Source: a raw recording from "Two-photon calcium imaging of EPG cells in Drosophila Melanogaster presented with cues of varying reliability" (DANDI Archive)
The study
The authors image EPG neurons, the head-direction (compass) cells of the Drosophila central complex, to ask how cue reliability shapes the head-direction signal and how cues are combined and learned. Flies get a visual stripe and/or wind, in closed loop (moves with the fly's turns) or open loop (independent of them).

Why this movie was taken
One of many recordings, not chosen for what it shows. Head-fixed adult female (fly 64, 60D05/GCaMP7f) walking on a ball; a bright stripe rotates around her in open loop, with speed, direction and position unknown. Two-photon imaging of EPG neurons in the protocerebral bridge, a row of glomeruli across the frame; each half maps the full circle of directions. GCaMP7f brightens with calcium. Top: fluorescence, mean of 12 planes (depth is lost). Bottom: rise above each pixel's 20th percentile in the clip, so steady signal is removed; leftover brain movement also shows. 138 frames, 0 to 29.88 s, about 0.22 s apart, two volumes averaged per frame. Motion-corrected in plane, smoothed, rotated 90 degrees, possibly mirrored; no scale. Cumulative heading (degrees), every 1 s from 0 to 27 s: 0 -82 -99 -113 -104 -86 -69 -76 -121 -130 -113 -46 -34 -65 -97 -90 -97 -93 -95 -72 -106 -96 -53 -17 -61 -104 -143 -130.

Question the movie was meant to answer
Where along the bridge is EPG activity, does its position or strength change over time, and how does any change relate to the fly's recorded turning?

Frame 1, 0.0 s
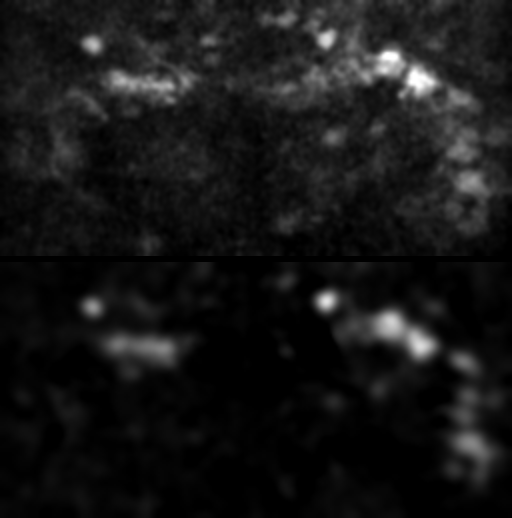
The EPG neurons hold the fly's sense of direction as a localized bump of activity. From other work, each EPG neuron takes input in one wedge of the ellipsoid body and sends an axon to one bridge glomerulus, so one bump in the ring appears as a matched pair, one per bridge half (PMC9477501). Recurrent excitation and broad inhibition keep the bump compact. Self-motion signals shift it when she turns, and visual inputs tie it to landmarks. Here the stripe rotates regardless of her turning, so the two sources can disagree, and the bump's path may show which one she follows.

At the start, the bridge already carries such a pair. In the brighter half, GCaMP7f calcium signal peaks in two neighbouring glomeruli midway along the arc; in the other half, a weaker band spans the middle. Both stand above their own baselines, so this is activity rather than only steady label. The outer glomeruli of the brighter half are near baseline. A string of weaker spots just outside them, and two compact round spots beside the bridge, do not line up with the glomeruli; they are probably cell bodies or other labelled tissue brought into view by residual brain movement. The halves' unequal brightness may reflect expression or depth.

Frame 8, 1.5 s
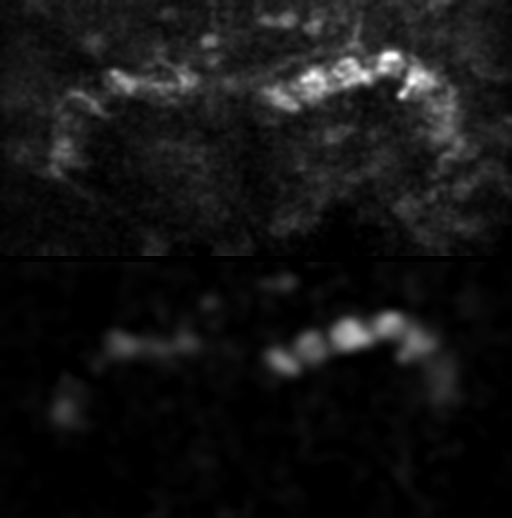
The EPG bump is moving around the ring and spreading as it goes. It holds its place for most of the first second, strongest in the two mid-arc glomeruli of the brighter half while their medial neighbour strengthens. From about 1.1 s the original pair fades; by 1.5 s the two innermost glomeruli have joined, and the peak is nearer the midline. In the other half, the middle band dims and a weak lateral signal appears. Medial on one side and lateral on the other is the same direction along the bridge, as expected of two copies of one bump.

She turned 82 degrees by 1 s, and one glomerulus spans roughly 45 degrees, so a one- to two-glomerulus shift could fit the turn. It seems late, though one-second heading samples hide the turn's timing. Slow GCaMP decay or the moving stripe could contribute.

The round spots and outer rise at 0 s vanished within 0.2 s, so brain movement, rather than EPG activity, probably caused them.

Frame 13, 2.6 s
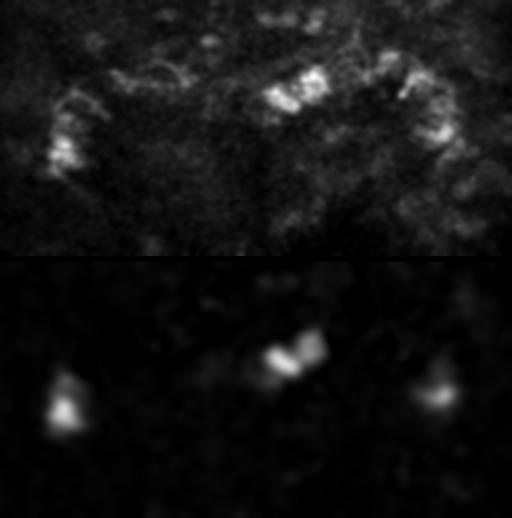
The EPG bump has finished moving and is compact again, now where the bridge map wraps around. In the brighter half, the mid-arc glomeruli fall silent by about 2.4 s while the two innermost and then the outermost brighten; in the other half, the lateral end rises steadily. From EPG anatomy, the two ends of each half represent neighbouring directions, so these spots are probably one bump, not several.

The change looks less like a compact bump sliding than a handover: old and new sites glow together until about 2.0 s, then only the new ones remain. The route around the ring is unclear. The third glomerulus leading at 1.5 s suggested medial travel, but the sixth lights briefly near 2.0 s, just before the seventh, so some activity also took the outer side. Recurrent excitation could build the new site while inhibition suppresses the old, although GCaMP decay would also prolong the overlap.

The peak moves about two glomeruli, roughly 90 degrees, while she turns only about 20. Total displacement now exceeds the one- to two-glomerulus shift I matched to her early turn. Delayed self-motion integration may contribute, but the moving stripe probably helps pull the bump; its position is unknown.

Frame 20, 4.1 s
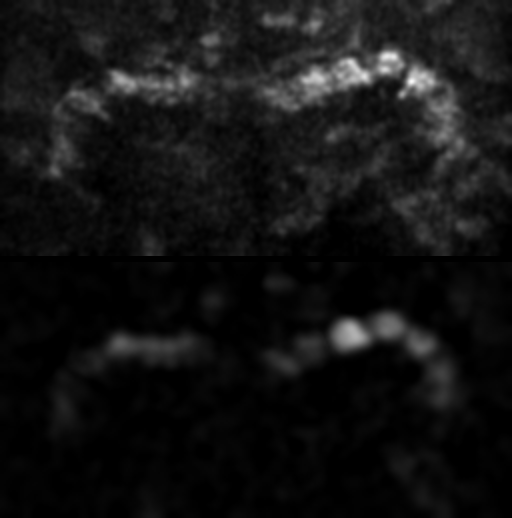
The EPG bump holds steady for about a second, then jumps to another part of the ring. Through 3.5 s, the wrap-around glomeruli stay active with only modest dimming, as expected if recurrent excitation sustains the bump. Between 3.7 and 3.9 s, activity falls there and spreads thinly across the brighter half. By 4.1 s, its third and fourth glomeruli from the midline dominate, while the other half's lateral end has faded and its middle-to-medial band has risen. The bump is back near its starting region, but weaker and broader.

This is another handover, probably competition between old and new sites, with GCaMP decay prolonging their overlap. The outer glomeruli of the brighter half start rising slightly early, hinting that the bump continued around the ring rather than reversing, but everything changes too fast to be sure.

Her heading changes only about 10 to 15 degrees, whereas the peak moves roughly 90 or more. Self-motion alone fits poorly; the rotating stripe is the likelier driver, though its position is unknown.

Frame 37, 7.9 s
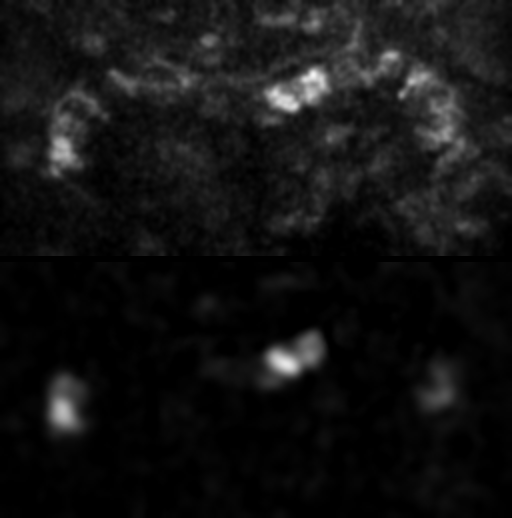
The EPG bump sharpens, edges laterally, then slides back to the bridge's wrap-around. By 4.8 s the broad activity has condensed into a strong bump at the brighter half's third and fourth glomeruli, with its partner in mid-arc of the other half, as expected when local excitation and broad inhibition settle on one direction. The fifth glomerulus joins from about 5.5 s, rivals the fourth by 5.9 s and is fading again by 6.5 s, while the partner extends medially and withdraws: a small lateral excursion of both copies. Activity then passes medially through the third, second and first as the partner moves laterally; by 7.9 s the wrap-around sites dominate. The second glomerulus lights on the way, so this transit looks more like a slide than a handover. The bump is weaker and broader at 7.2 s, perhaps partly because averaging and GCaMP decay smear movement.

Her heading rises about 35 degrees by 6 s, the time of the lateral excursion, then falls about 50 by 8 s, the same sign as in her first turn, when the bump also moved medially. Self-motion may therefore contribute, but roughly three glomeruli, about 135 degrees, exceeds the turn, so the stripe probably contributes too.

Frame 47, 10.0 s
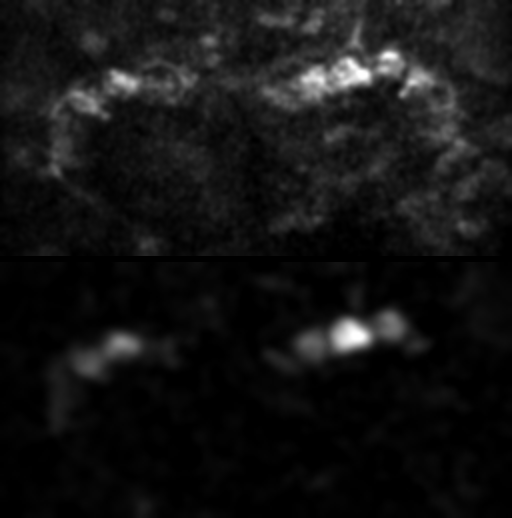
The EPG bump holds at the wrap-around, then reverses and slides back the way it came. Until 8.5 s the brighter half's innermost glomerulus leads, with the other half's lateral end as partner. By 8.9 s the second glomerulus has caught up, and by 9.4 s it leads. The last step is fast: the third appears at 9.6 s and dominates by 10.0 s, flanked by the second and fourth, as the partner shifts medially. The faint outer wrap-around activity in the brighter half is gone. Neighbours light in sequence, as expected if excitation pushes the bump along the ring; the fading first and second glomeruli may partly reflect GCaMP decay.

Her turning also reverses, from about -9 degrees (8 to 9 s) to +17 (9 to 10 s), matching the direction of motion. But the peak moves about two glomeruli, roughly 90 degrees, so the stripe probably contributes. A larger turn of the same sign, 67 degrees, comes by 11 s; part of the bump's shift precedes it.

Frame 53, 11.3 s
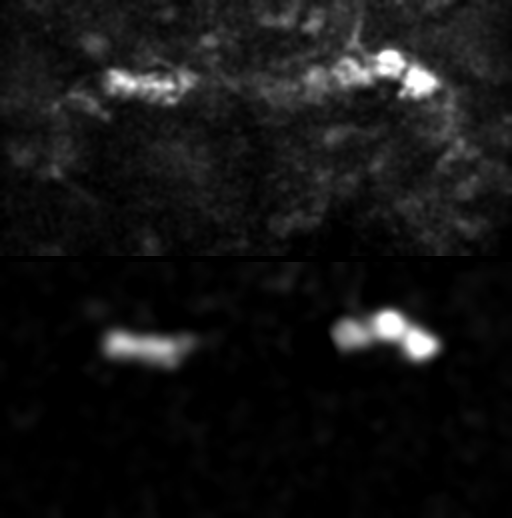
The EPG bump keeps sliding laterally in the brighter half, in two steps with a pause between them. By 10.3 s the second glomerulus fades and the fourth brightens. From 10.5 to 10.9 s the third and fourth share the activity, with little movement. The fifth then rises quickly, visible at 11.1 s and matching the fourth by 11.3 s, as the third dims. The partner loses its lateral end and extends medially, so the two copies stay in register. Each new site lights beside an active one, as expected of a bump pushed along the ring.

The peak moves about one and a half glomeruli, roughly 70 degrees. Her turn by 11 s is 67 degrees, with the same sign as the earlier turn in this direction, making this the best match to self-motion so far. Yet the fifth also joined about 5.7 s earlier, when her turn was only about 17 degrees, so the stripe could be bringing the bump back. In other work, EPG bump amplitude varies with turning speed (PMC5440168). Here the bump is only slightly stronger than at 5.9 s despite the much faster turn, though the brightest glomeruli are near the display limit, so a turning gain is not clear.

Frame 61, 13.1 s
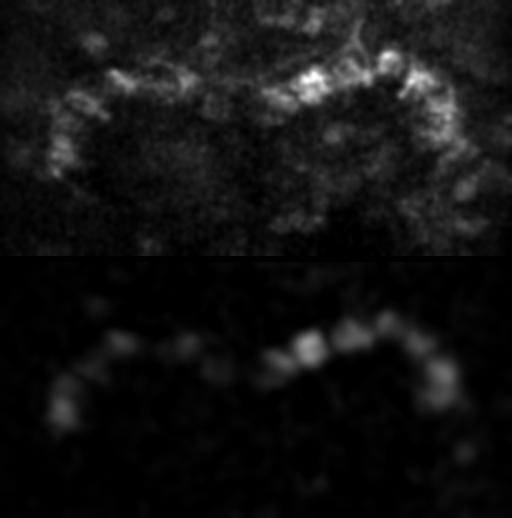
The EPG bump holds, edges back medially, then breaks apart as activity passes to the opposite side of the ring. Until 11.6 s the brighter half's fourth and fifth glomeruli dominate. By 12.0 s the third strengthens, and the partner gains a faint lateral edge, so both copies shift together. At 12.4 s the third to fifth are still strong, with a trace in the sixth. By 12.9 s these dim sharply while both flanks light. At 13.1 s the second glomerulus leads, with the first and outer sites active and the other half's lateral end as partner: wrap-around directions, but weak and broad.

Spread on both sides argues against a simple slide. A competing input, probably the stripe, may have weakened the old bump before recurrent excitation rebuilt a new one; fast rotation blurred by GCaMP decay and averaging is another possibility.

Her heading changes +12 degrees by 12 s, then -31 by 13 s. The second has the sign of medial motion, but cannot alone explain a shift of two or more glomeruli.

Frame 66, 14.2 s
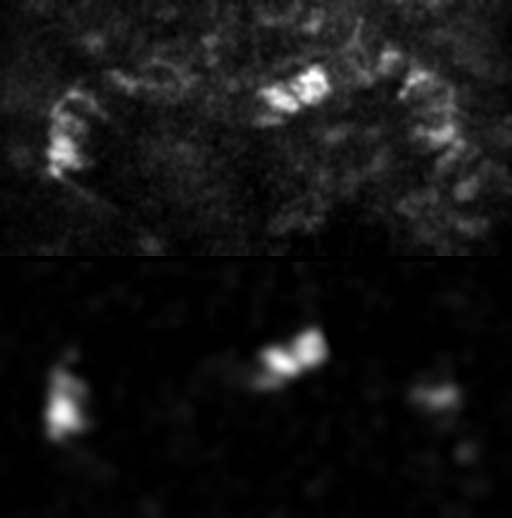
The EPG network settles on one direction again, rebuilding a strong, compact bump at the wrap-around. The brighter half's middle glomeruli, still glowing weakly at 13.1 s, go nearly dark by 13.5 s, while its innermost glomerulus overtakes the second and the other half's lateral end brightens. The outer activity shrinks to the outermost glomerulus, so the flanks that looked separate now fit one bump spanning the join in the map. From 13.7 s it mostly holds, with the second glomerulus strengthening to nearly match the first.

Growth at the winning site while other directions fall silent is what recurrent excitation with broad inhibition would produce; some of the fading is probably GCaMP decay.

Her heading falls another 32 degrees by 14 s, matching the sign and rough size of this small medial shift. Since 12 s, however, she has turned only 63 degrees while the peak moved about three glomeruli, roughly 135 degrees, so the stripe probably still contributes.

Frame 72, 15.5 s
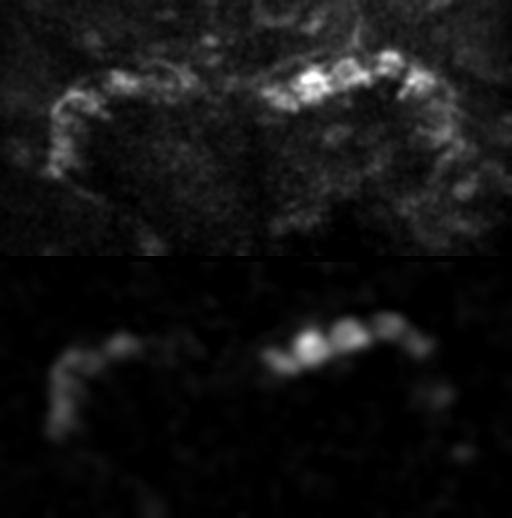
The EPG bump holds at the wrap-around for about a second, then abruptly spreads toward the middle of the ring's map. Until 15.0 s the brighter half's first two glomeruli stay active, but the second takes the lead as the first and the other half's lateral end slowly dim, a small drift. At 15.3 s the third glomerulus is barely visible; by 15.5 s the third, fourth and fifth all glow, with the second still strongest. The partner stretches medially too, so both copies are moving in register, weaker and broader.

Several sites rise within one frame, so a very fast slide blurred by averaging and a handover between competing sites both fit. GCaMP decay probably prolongs the old activity.

Her heading changes only +7 degrees by 15 s and -7 by 16 s. Unless a brief turn fell between samples, self-motion cannot explain this, making it one of the clearer cases for the rotating stripe as driver.

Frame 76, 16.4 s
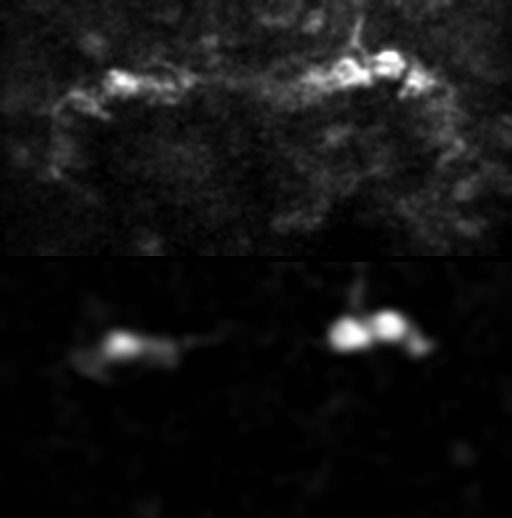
The EPG bump completes its move and sharpens on a new direction, now mid-map. Within about 0.2 s the lead in the brighter half passes from the second glomerulus to the third. By 15.9 s the first is dark and the second faint, and from 16.1 s the fourth rises to nearly match the third, with a weaker fifth. In the other half the lateral end goes silent as the mid-arc site strengthens, so both copies stay in register.

The peak passes through neighbouring sites, which favours a fast slide over a simple handover, although the early, broad spread to the fifth leaves both possible. The narrowing and strengthening fit recurrent excitation and broad inhibition. A thin neurite beside the third glomerulus also brightens, probably carrying calcium signal from the active EPG cells.

The peak shifts about 70 degrees, while her heading changes only -7 by 16 s, opposite in sign to earlier turns accompanying lateral motion. This strengthens the case for the stripe as driver.

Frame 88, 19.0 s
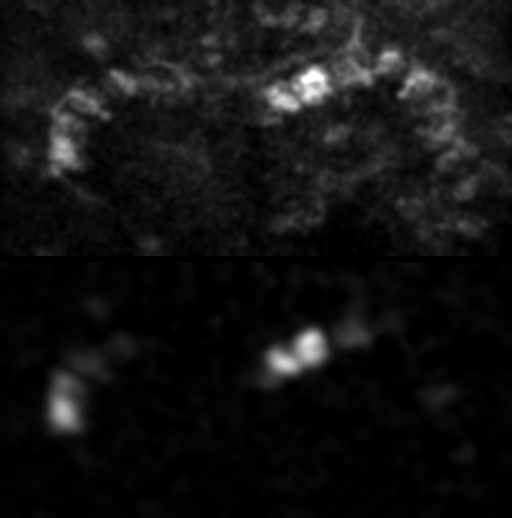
The EPG bump loses its firm hold on one direction, wavers, then re-forms at the wrap-around. It first edges laterally: by 17.2 s the brighter half's fifth glomerulus has joined the fourth as the strongest pair while the third dims, and the partner extends medially. By 17.7 s activity is weaker and spans the second to fifth. The balance tips medially at 18.1 s and partly back at 18.5 s. By 19.0 s the first and second glomeruli dominate, the fourth and fifth are nearly silent, and the other half's lateral end is bright.

Weak, broad activity followed by a compact bump suggests that competing inputs unsettled the network before recurrent excitation and broad inhibition picked one direction; averaging and GCaMP decay may add to the breadth.

Her heading changes only +4 and -2 degrees by 18 s, then +23 by 19 s, the sign that earlier accompanied lateral motion. The peak instead moves medially about three glomeruli from 17.2 s, roughly 135 degrees, so self-motion fits poorly and the stripe is the likelier driver.

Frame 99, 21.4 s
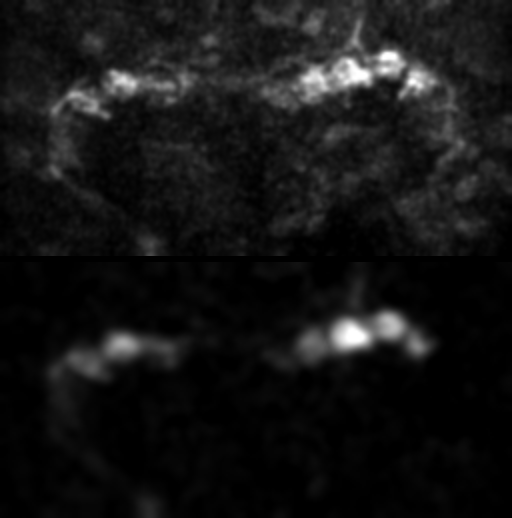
The EPG bump holds at the wrap-around for almost two seconds, then moves quickly back to mid-map. Until 20.5 s the brighter half's first two glomeruli and the other half's lateral end stay bright while other directions are nearly silent. The first briefly gains on the second, a small medial drift that fits her -34 degree turn by 20 s. At 20.9 s the third appears faintly; by 21.4 s it leads, with the fourth and fifth active and the second fading. The partner shifts medially in register. The neurite by the third glomerulus brightens again, as at 16.4 s.

Her heading changes +10 degrees by 21 s and +43 by 22 s, the right sign for this shift of roughly 70 to 90 degrees, so self-motion may help. But activity has now crossed from wrap-around to mid-map at about 3.9, 9.8, 15.5 and 21.2 s, every 5.7 s or so, as a repeating stripe cycle would produce. Her heading is not independent of this rhythm: it dips near 3, 9, 14 and 20 s, before each crossing, so she may be turning partly in response to the stripe. Regular timing alone therefore cannot separate the two inputs. The crossing at 15.5 s, with almost no turning, is the stronger evidence for the stripe.

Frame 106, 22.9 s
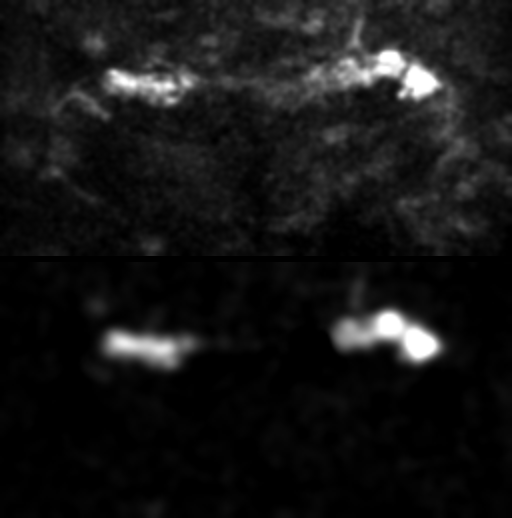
The EPG bump settles mid-map, then moves quickly one step further laterally. From 21.6 to 22.2 s it narrows onto the brighter half's third and fourth glomeruli as the second and the early glow in the fifth fade, as expected when inhibition trims the flanks. The fifth returns at 22.5 s, is bright by 22.7 s and leads with the fourth by 22.9 s, while the third dims. The partner loses its lateral site and strengthens medially, so the two copies stay in register.

The peak moves a little over one glomerulus, perhaps 50 to 70 degrees. Her heading changes +43 degrees by 22 s and +36 by 23 s, so sign and rough size fit self-motion, with a lag. Yet the fifth also joined near 5.5, 11.1 and 17.0 s, the third time with almost no turning; this recurrence every 5.7 s or so suggests the stripe brings the bump here. The brighter half is about as strong on these visits whether she turns fast or hardly at all, which weakens the idea of a turning gain, though its brightest glomeruli are at the display limit; the dimmer half is about a fifth stronger this time.

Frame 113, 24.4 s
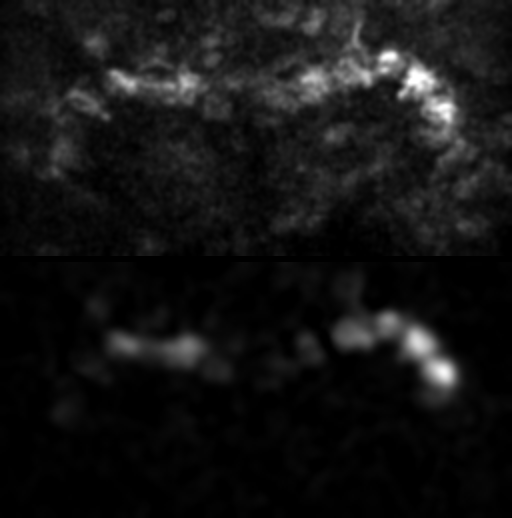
The EPG bump first gives ground medially, then reverses and advances farther laterally than it has led before. From 23.1 to 23.8 s the brighter half's fifth glomerulus dims while the third strengthens and the second appears faintly; the partner gains a faint lateral edge, so both copies shift together. The fifth recovers at 24.0 to 24.2 s and the sixth lights beside it. By 24.4 s the sixth leads with the fifth, while the third and fourth fade, partly at the pace of GCaMP decay, and the partner's weight moves medially. The bump is now broader, with activity spread over more glomeruli rather than clearly reduced in total.

Her heading falls 44 degrees by 24 s, matching the sign and rough size of the first shift, then another 43 by 25 s, opposite to the second. Self-motion may contribute to the retreat, but similar retreats followed the fifth glomerulus's peak near 6.3, 11.8 and 17.6 s, the last with almost no turning, so it may equally belong to the stripe-locked cycle. The advance is better explained by the stripe. This lateral step revives the possibility that the breakup at 13.1 s involved continued rotation through the outer glomeruli rather than a reversal.

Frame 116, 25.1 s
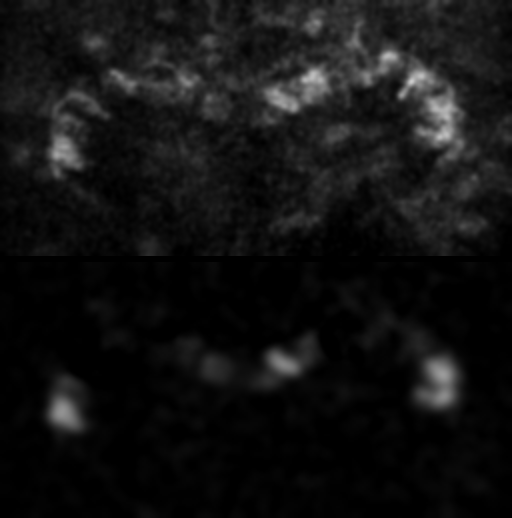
The EPG bump leaves mid-map and gathers around the join where the bridge map wraps, now weighted toward the outer side. In the brighter half, the seventh glomerulus rises beside the sixth and nearly matches it by 25.1 s, while the third to fifth fade almost to baseline. The first rises from 24.6 s and steadily gains, while the second stays faint. The other half's lateral end switches on as its mid-arc band fades, leaving a faint remnant that has crept to its innermost part.

Fifth, sixth, seventh and then first is the order expected of a bump carried laterally through the outer glomeruli and across the join, and the partner's drift toward the midline agrees. The faint second is mostly activity left from the retreat at 23.8 s, so there is little sign of separate recruitment on the far side; GCaMP decay probably prolongs the old activity.

Her heading falls 43 degrees by 25 s, a sign that earlier accompanied medial motion, so self-motion fits a lateral path poorly. Activity crossed from mid-map to the wrap-around near 1.8, 7.1, 13.1, 18.7 and now 24.7 s, 5.4 to 6 s apart, again pointing to a repeating stripe cycle.

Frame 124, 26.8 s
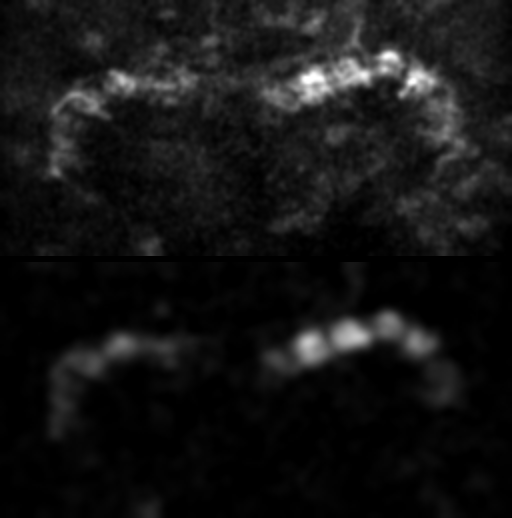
The EPG bump crosses the join in the bridge map, settles, then abruptly spreads toward mid-map. From 25.1 to 25.7 s the brighter half's sixth glomerulus goes dark and the seventh starts to dim, while the first and then the second strengthen. Through 26.2 s the second gains a slight lead and the other half's lateral end stays bright, a compact bump that recurrent excitation and inhibition would maintain. At 26.6 s the third to fifth rise faintly together; by 26.8 s the third leads, the second remains bright, and the partner stretches medially.

The sixth-to-third sequence supports one-way travel around the ring this time, though the clear medial slide at 6.5 s shows not every cycle looked like this. The final spread could be a fast slide blurred by averaging and GCaMP decay, or a handover.

Her heading falls 39 degrees by 26 s, opposite to this drift's expected sign, then rises only 13 by 27 s. Another wrap-around departure about 6 s after the last again favours the stripe as driver.

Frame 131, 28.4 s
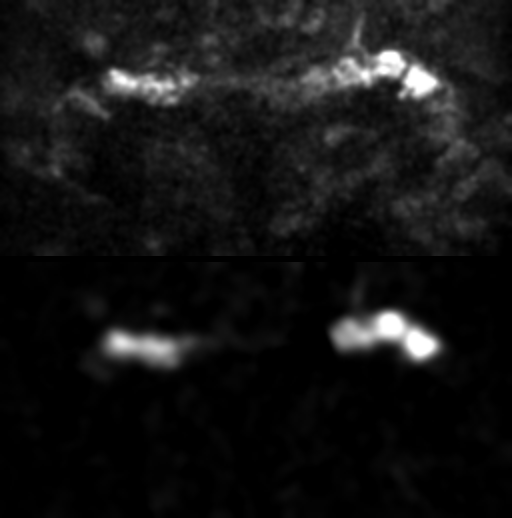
The EPG bump condenses mid-map, holds, then quickly steps laterally. From 27.0 s the brighter half's third glomerulus leads; by 27.5 s the second is dark and the early glow in the fifth has faded, leaving a compact third-fourth pair through 27.9 s. Because the fifth dims before its later rise, its early glow probably reflects broad recruitment trimmed by inhibition, weakening the fast-slide explanation I offered at 26.8 s. At 28.1 s the fifth recovers, and by 28.4 s it and the fourth are very bright while the third fades. The partner strengthens medially, in register. The neurite brightens and dims with the third glomerulus, supporting its link to those EPG cells.

The peak moves about two glomeruli, roughly 90 degrees. Heading rose 13 degrees by 27 s, then is not reported, so turning cannot be tested for the final step or its added strength. Still, the fifth's return, again 5 to 6 s after the last, fits a repeating stripe cycle.

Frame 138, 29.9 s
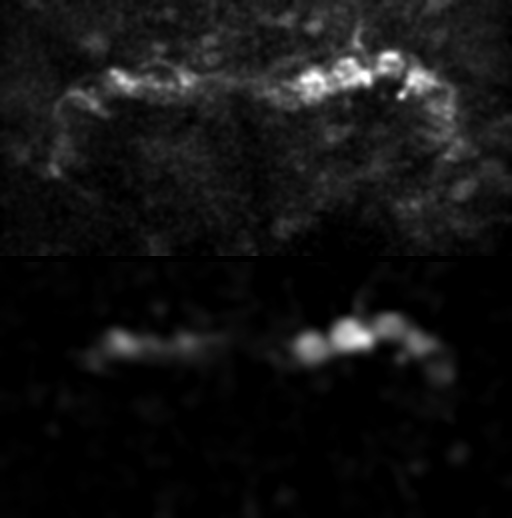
The EPG bump holds, then loosens and shifts medially as the recording ends. Through 28.8 s the brighter half's fourth and fifth glomeruli dominate. By 29.2 s the third has strengthened to rival them; by 29.4 s it leads while the fourth and fifth dim, and the second rises through 29.7 s. The partner's medial band fades until its lateral part leads, so both copies shift together. Neighbours light in order, as in the medial slide at 6.5 s, but a faint sixth at 29.9 s gives some of the two-flanked breadth seen at 12.9 s. Competing inputs may be weakening the bump, with GCaMP decay slowing the old sites' fade.

The peak moves roughly 50 to 70 degrees and is still mid-map; without heading data, turning cannot be tested. The same loosening followed the fifth glomerulus's peak about 5.7 s earlier, so it fits the recurring cycle. Across the clip, her heading also swings with that period, so turning and bump are correlated. But the heading swings are smaller than the bump's travel, and the bump completed its cycle even when she barely turned near 15 to 18 s. This favours the stripe as main driver, though its unknown path leaves that unproven.

